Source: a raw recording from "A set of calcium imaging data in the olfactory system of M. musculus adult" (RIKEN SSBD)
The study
In vivo two-photon GCaMP imaging at several stages of the adult mouse olfactory system, comparing activity during nasal airflow and during odors at several dilutions.

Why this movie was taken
It is one trial of a concentration series with ethyl hexanoate, amyl acetate and blank trials. The mouse is tracheotomized, with artificial sniffing (one cycle per 0.6 s, inferred). GCaMP3 reports calcium in olfactory bulb mitral/tufted cells, probably dendrites in glomeruli (inferred); no structure is labelled. Odor: ethyl hexanoate 1:100, read from the file label. Stimulus times are not recorded; onset near 55 s is inferred from other trials' signals, and the end is unknown. Both panels show the same 473 x 24 µm strip (0.66 µm per pixel, enlarged 3x). Top: fluorescence, fixed contrast. Bottom: dF/F against the 48-53 s mean; black no change, red +30%, yellow +80%, white +150% or more, blue -25%, cyan -50%. 202 frames, 0.109 s apart, each the mean of 3 scans, cover 48.0-69.8 s of a 73 s recording. Smoothing hides fine detail; the detector offset is not subtracted, and motion and bleaching are uncorrected.

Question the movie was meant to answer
Does mitral/tufted calcium change around the inferred odor time and, if so, where, in which direction and with what timing relative to the sniff cycle?

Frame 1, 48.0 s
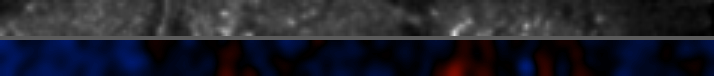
Mitral and tufted cells carry the olfactory bulb's output. Each usually sends one apical dendrite into a single glomerulus, where axons of sensory neurons sharing one odorant receptor release glutamate onto it, while periglomerular and short-axon cells restrain both sides. GCaMP3 in these cells reports calcium entering during depolarization and spiking, though more slowly than the spikes themselves. The fine mottled neuropil with brighter spots fits dendritic tufts, with the darker gaps perhaps vessels or borders between glomeruli, but a strip 24 µm tall cannot settle that.

Because the mouse breathes through its trachea, the pump alone sets nasal airflow. In other work many sensory neurons also respond to airflow pressure, so each 0.6 s cycle may drive the bulb even without odor. Ethyl hexanoate at 1:100, expected near 55 s, should add receptor-specific excitation to some glomeruli, and perhaps inhibition to others.

Now, about 7 s before that, the cells are probably in their ongoing, odor-free state. Calcium sits slightly below its own baseline mean along much of the strip, and modestly above it in a few patches, most strongly beside the brightest process. This uneven pattern could reflect sniff phase or spontaneous firing; at that bright edge, slight tissue movement could mimic it.

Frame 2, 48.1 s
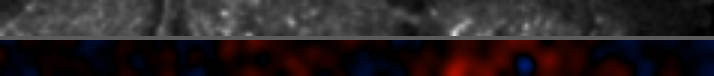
Mitral and tufted dendrites along much of the strip may be starting a weak, shared calcium rise. Within 0.11 s, the broad stretch that sat just below its mean has returned to about baseline. Modest increases have widened through the middle and around the brightest process, while one small spot nearby stays below baseline.

Such a spread across what are probably several glomeruli would fit a common drive better than one receptor's input: for example, an airflow pulse that excites many sensory neurons, with tufted and mitral cells depolarizing together. GCaMP3 can begin to rise this fast, but it falls more slowly, so successive cycles should partly overlap.

One step cannot establish this, because the change is only a few to perhaps 20% and slight tissue movement could also brighten many dendrites at once. Sniff drive predicts a return about every five to six frames. At nearly 7 s before the inferred onset, odor is an unlikely cause.

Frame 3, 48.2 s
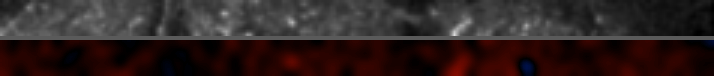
Mitral and tufted dendrites now share a weak calcium rise along almost the whole strip. Nearly all the tissue sits slightly above its baseline mean, only about 2 to 5% on average and up to roughly 15% beside the brightest process, including the dim end that was at or below it 0.11 s ago. The rise has become more even rather than stronger: the patch around the brightest process has narrowed without gaining.

This supports a drive common to many glomeruli, probably an airflow pulse reaching sensory neurons with many different receptors. The rise in the sparsely labelled end may be partly out-of-focus fluorescence from active dendrites above or below the plane. A small axial shift of the brain, perhaps locked to the same pump, could also brighten everything together.

One small spot stays below baseline while its surroundings rise. It could be a locally inhibited dendrite, but a bright process displaced slightly from its average position would look the same. If the sniff cycle is responsible, the shared signal should fall within the next few frames.

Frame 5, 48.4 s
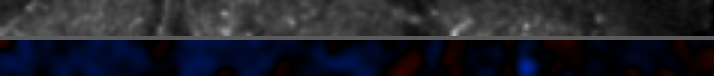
Mitral and tufted dendrites are now losing the shared calcium signal, as a sniff-driven input predicts. The rise breaks into a mixture around baseline within 0.11 s, and one frame later the densely labelled half lies on average 3-5% below its mean. Dipping below that mean need not imply inhibition, since the mean averages over whole sniff cycles and a trough between airflow pulses would fall under it. Sensory input is probably waning while calcium is pumped out.

The fall is quick for GCaMP3, which usually decays over several hundred milliseconds, so a focus shift locked to the pump may contribute. Sideways movement is a poor explanation, because the structures keep their places through the cycle. The tissue around the brightest process and the sparsely labelled end fall less and less uniformly.

The small low spot dims further along with its surroundings, so it is not simply opposing the shared drive. A return of the rise near 48.8 s would support sniff locking, but would not exclude pump-locked changes in focus.

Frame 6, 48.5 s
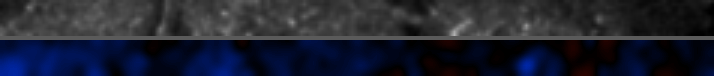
Mitral and tufted dendrites are probably near the trough between two airflow pulses, with sensory input at its weakest and calcium still being cleared. In the densely labelled half of the strip the signal sinks further, to roughly 10-15% below its mean at the far end. That is about 0.3 s after the shared rise, half a pump cycle, as sniff-driven input predicts.

The fall is now unequal along the strip. Tissue around the brightest process and toward the sparsely labelled end stays near baseline, with a few weak increases. Glomeruli may differ in how strongly or when airflow drives them, perhaps because their receptors differ in airflow sensitivity. A slight tilt or focus shift could also dim one end more than the other, and a single cycle cannot separate these.

The small low spot remains low while its neighbours hold near baseline, so local inhibition and displacement both remain possible.

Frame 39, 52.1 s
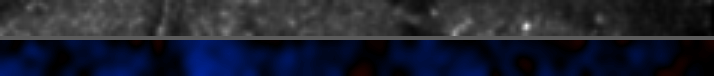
Mitral and tufted cells remain in an odor-free, probably sniff-driven rhythm. Before returning to the present low state, their shared calcium signal rose and fell within about 0.5 s, close to one pump cycle. The dendrites around the brightest process rose first, near 51.7 s, and the densely labelled far end peaked about 0.1 s later, at roughly 5-14%. That process also led at 48.0 s, and the blank trial shows the same lead of just under 0.1 s, so these glomeruli probably have different airflow latencies. The tissue hardly moves sideways with the pump, though a change of tilt in depth remains possible.

One group of dendrites beside the dark gap in the densely labelled half stayed below baseline throughout this cycle. Its cells may be weakly driven or inhibited at present. Its fine structure stays in place and its level also wanders slowly in other trials, so a slow swing in activity is likelier than drift in focus.

The small low spot is now bright throughout the cycle and near or slightly above its mean. It brightened gradually, by about three quarters, between about 49.0 and 50.4 s without shifting, while its neighbours did not. A local calcium rise fits this better than refocusing of the tissue, and it raised the baseline against which the spot first looked low, so its earlier deficit need not mean inhibition.

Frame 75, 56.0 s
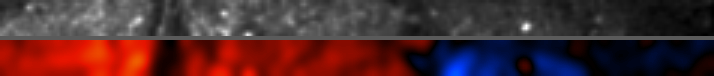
Mitral and tufted cells in the densely labelled half are now strongly excited, probably by ethyl hexanoate arriving with an airflow pulse, while those beyond the second gap are suppressed. Suppression came first. After the pulse at 54.8 s the dendrites beyond that gap sank to about 6-9% below baseline by 55.2-55.4 s and stopped following the pump. The far end also missed the next rise, yet the group beside the first gap recovered by about 12 points at that moment, so an airflow pulse probably did arrive.

From 55.7 s the dendrites between the gaps rise first, reaching about 15-20%. The far-end group follows about 0.1 s later and overtakes them at 20-40%, well above the earlier airflow rhythm. This staggered order suggests at least two glomeruli whose receptors differ in sensitivity or latency. The rise stops sharply at the second gap, as a glomerular border would predict and whole-field motion would not.

The formerly bright process loses about 30% of its fluorescence, but the bright spot some 45 µm away does not and neither moves, so drift is unlikely. The same territory loses its rhythm in the two weaker ethyl hexanoate trials compared, and keeps it in the blank. Inhibition through short-axon and periglomerular cells could cause this, as could reduced sensory drive: in other work suppressed mitral/tufted glomeruli usually also receive less glutamate [PMC8059884].

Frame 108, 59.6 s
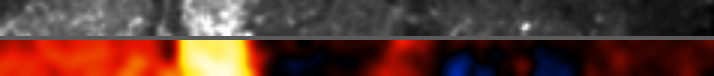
One group of mitral/tufted dendrites beside the first dark gap is now powerfully excited. Its calcium climbed in steps with successive airflow pulses, from about 20% at 56.0 s to about 100% at 57.9 s, and has since held at 85-115% on average. Its sharply bounded, roughly 45 µm width fits a section through one glomerulus, whose receptor ethyl hexanoate probably activates strongly; whole mouse glomeruli are typically nearer 80 µm across [PMC12686850], so the strip may cut this one off-centre. Tissue shift cannot easily explain this doubling, because neighbouring structures stay in place. Each pulse still adds a peak, so sniff-timed input rides on a sustained elevation, helped by slow GCaMP3 decay.

The far-end dendrites follow nearly the same rhythm. They peaked near 50% at 57.9 s and now swing between about 15 and 35%, fitting weaker drive. The stretch between the gaps, which I treated as one group at 56.0 s, divides functionally: most rose to about 20% for two pulses and was back near baseline by 57.5 s as the strong group grew, while a small patch near the second gap holds about 20%. Lateral inhibition recruited by the strong glomerulus could cause that loss, as could adaptation of its sensory input.

Beyond that gap the suppression is already easing, from about 9% to 1-3% below baseline on average, with weak airflow rises returning.

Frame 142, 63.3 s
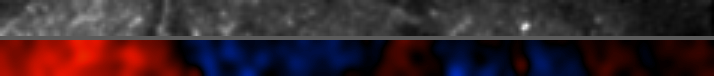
The strongly driven glomerulus has lost its excitation. Its dendrites still peaked near 110% at 60.8 s, then fell to about 20% by 62.0 s and now lie about 6% below baseline, with bright processes inside it still recognizable in place. The last clear pump peak came at 61.4 s, and they do not recover now when the far-end dendrites turn upward. Odor removal near 61 s is the likeliest cause: in three other odor trials of this series, excitation or suppression is also released abruptly about 6 s after the first responses. The fall then shows calcium and GCaMP3 clearing, though inhibition may hasten it.

The far-end dendrites still reached about 43% at 61.4 and 62.6 s and now hold about 20-25%, rising and falling with the pump. The two groups have therefore uncoupled since 59.6 s, so simple washout shared by both does not readily explain the difference. Far-end input may outlast the odor, as glutamate release does in some glomeruli in other work [PMC8059884], perhaps because its receptor responds to the lower concentrations that linger.

The neighbouring stretch is now uniformly about 4% below baseline with hardly any pump rhythm even though the strong glomerulus is quiet. That weakens ongoing lateral inhibition from that glomerulus as the cause, leaving longer-lasting inhibition or reduced sensory drive. Beyond the second gap, airflow rises have returned around a near-baseline level.

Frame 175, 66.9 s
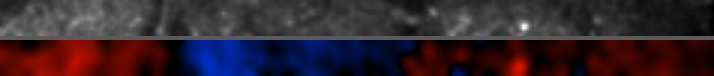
Mitral and tufted dendrites at the far end have returned to a weak airflow-like rhythm, and what looks like the odor excitation has largely gone. Their peaks have waned over several cycles, from about 28% at 63.8 s to 20% at 64.4 s and 13% now, with troughs near 3%. A gradual loss like this fits slowly waning input.

The formerly strong glomerulus has sunk further, to about 15% below baseline, and barely follows the pump. Its deficit closely matches the territory that had been excited, but the adjoining stretch is also about 6% low and has lost its rhythm. The same two territories stay low with a weak rhythm after ethyl hexanoate at 1:300, and not in the blank, so an odor-linked after-suppression is likelier than bleaching. Lasting inhibition, receptor adaptation or intrinsic hyperpolarization could each cause it.

Beyond the second gap, dendrites have regained airflow-timed rises of about 8% on average, higher at bright processes, peaking 0.1-0.2 s before the far end, much as in the odor-free period. This recovery fits reversible suppression. The tissue here has also slid sideways by about 1 µm since the odor, which can distort the bright edges but would not restore a rhythm.

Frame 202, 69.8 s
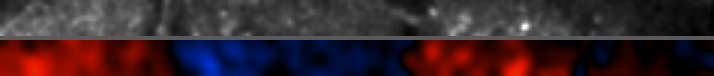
Mitral and tufted dendrites at the two flanks still follow the pump, while those between the gaps remain suppressed. The far-end dendrites fall from about 22% above baseline, higher at their outer edge, to 8%, then climb back to about 16% within one cycle. Dendrites beyond the second gap swing between about 4 and 13% and begin recovering about 0.1 s before them, again fitting an earlier airflow phase. The far-end peak exceeds both the odor-free one and the roughly 13% at 66.9 s, so its drive has strengthened again: residual odor, enhanced airflow drive or slight drift could contribute.

The formerly strong glomerulus stays about 10% low, with little pump rhythm, more than six seconds after its excitation ended. GCaMP3 decay cannot explain so long an undershoot. The adjoining stretch is about 5-7% low, so the deficit is not confined to the excited glomerulus. Lasting local inhibition or weakened sensory input is plausible. Bleaching is an unlikely sole cause, because both flanks lie above baseline and the blank keeps its rhythm in this territory. The sparse end is back near baseline, perhaps through weak drive or noise.

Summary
Mitral and tufted dendrites receive glomerular input from sensory neurons driven by airflow and odor, while local interneurons restrain them. From 48 to about 55 s, their calcium rose and fell weakly (a few percent to about 10%) with the 0.60 s pump period, and dendrites beyond the second gap led the far end by just under 0.1 s.

From about 55.2 s the dendrites beyond the second gap were suppressed and lost this rhythm, and the far end missed one rise. At 55.8-56.0 s the densely labelled half became excited, probably by ethyl hexanoate. The far end reached 20-40%, then peaked near 50% at 57.9 s. Beside the first gap, one probable glomerulus climbed pulse by pulse to 85-115%. Neighbouring dendrites rose for two pulses, then returned to baseline.

From about 61 s the strong glomerulus lost its excitation, falling below baseline by 63 s, while the far end stayed active with pump modulation and waned over about 62.7-64.5 s. Dendrites beyond the second gap regained their rhythm. The territory between the gaps stayed low to 69.8 s.

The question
Yes, in several directions. Calcium changes near the inferred odor time: suppression beyond the second gap from about 55.2 s, then excitation from 55.8-56.0 s, strongest beside the first gap and weaker at the far end. The blank keeps its 0.6 s rhythm and shows at most a rise of about 25% beside the first gap. The peak there falls with dilution, about 115, 65 and 33% at 1:100, 1:300 and 1:2700. These controls, and structures that stay in place at onset, argue against motion or bleaching. Amyl acetate also excites both groups, so they are not specific to ethyl hexanoate.

Far-end pulses recur about every 0.6 s before, during and after excitation, apart from the missed one. In four odor trials, responses begin and are released about 6 s apart, so the odor probably ended near 61 s here. Exact sniff phase and odor latency remain unresolved without pump and valve records, and each condition compared is a single trial.

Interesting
1. The strong glomerulus lost its excitation within about 1-2 s of the likely odor end, while the far end stayed active for a few seconds more. Receptors sensitive to lingering odor, or prolonged glutamate release, could uncouple them. I am confident of the difference, not its cause. Imaging glutamate release alongside the dendrites, with measured odor in the nose, would separate input from output effects.

2. The territory between the gaps stayed about 5-15% low, with little pump rhythm, through 69.8 s. The 1:300 trial repeats this and the blank does not, so an odor-linked after-suppression is likely, although the strong patch was already low before the odor and the tissue slid by about 1 µm late in the trial. Repeated trials, a static red reference and local GABA-receptor blockade would test whether it is inhibition or weakened input.

3. Far-end calcium missed one rise just before its excitation. The same happens in both weaker ethyl hexanoate trials compared, but not in the blank or amyl acetate trial, and the group beside the first gap rose in that cycle. Early odor-evoked suppression is therefore likelier than a missed airflow pulse. Recording nasal pressure and odor concentration, with glutamate imaging, would show whether it is presynaptic.

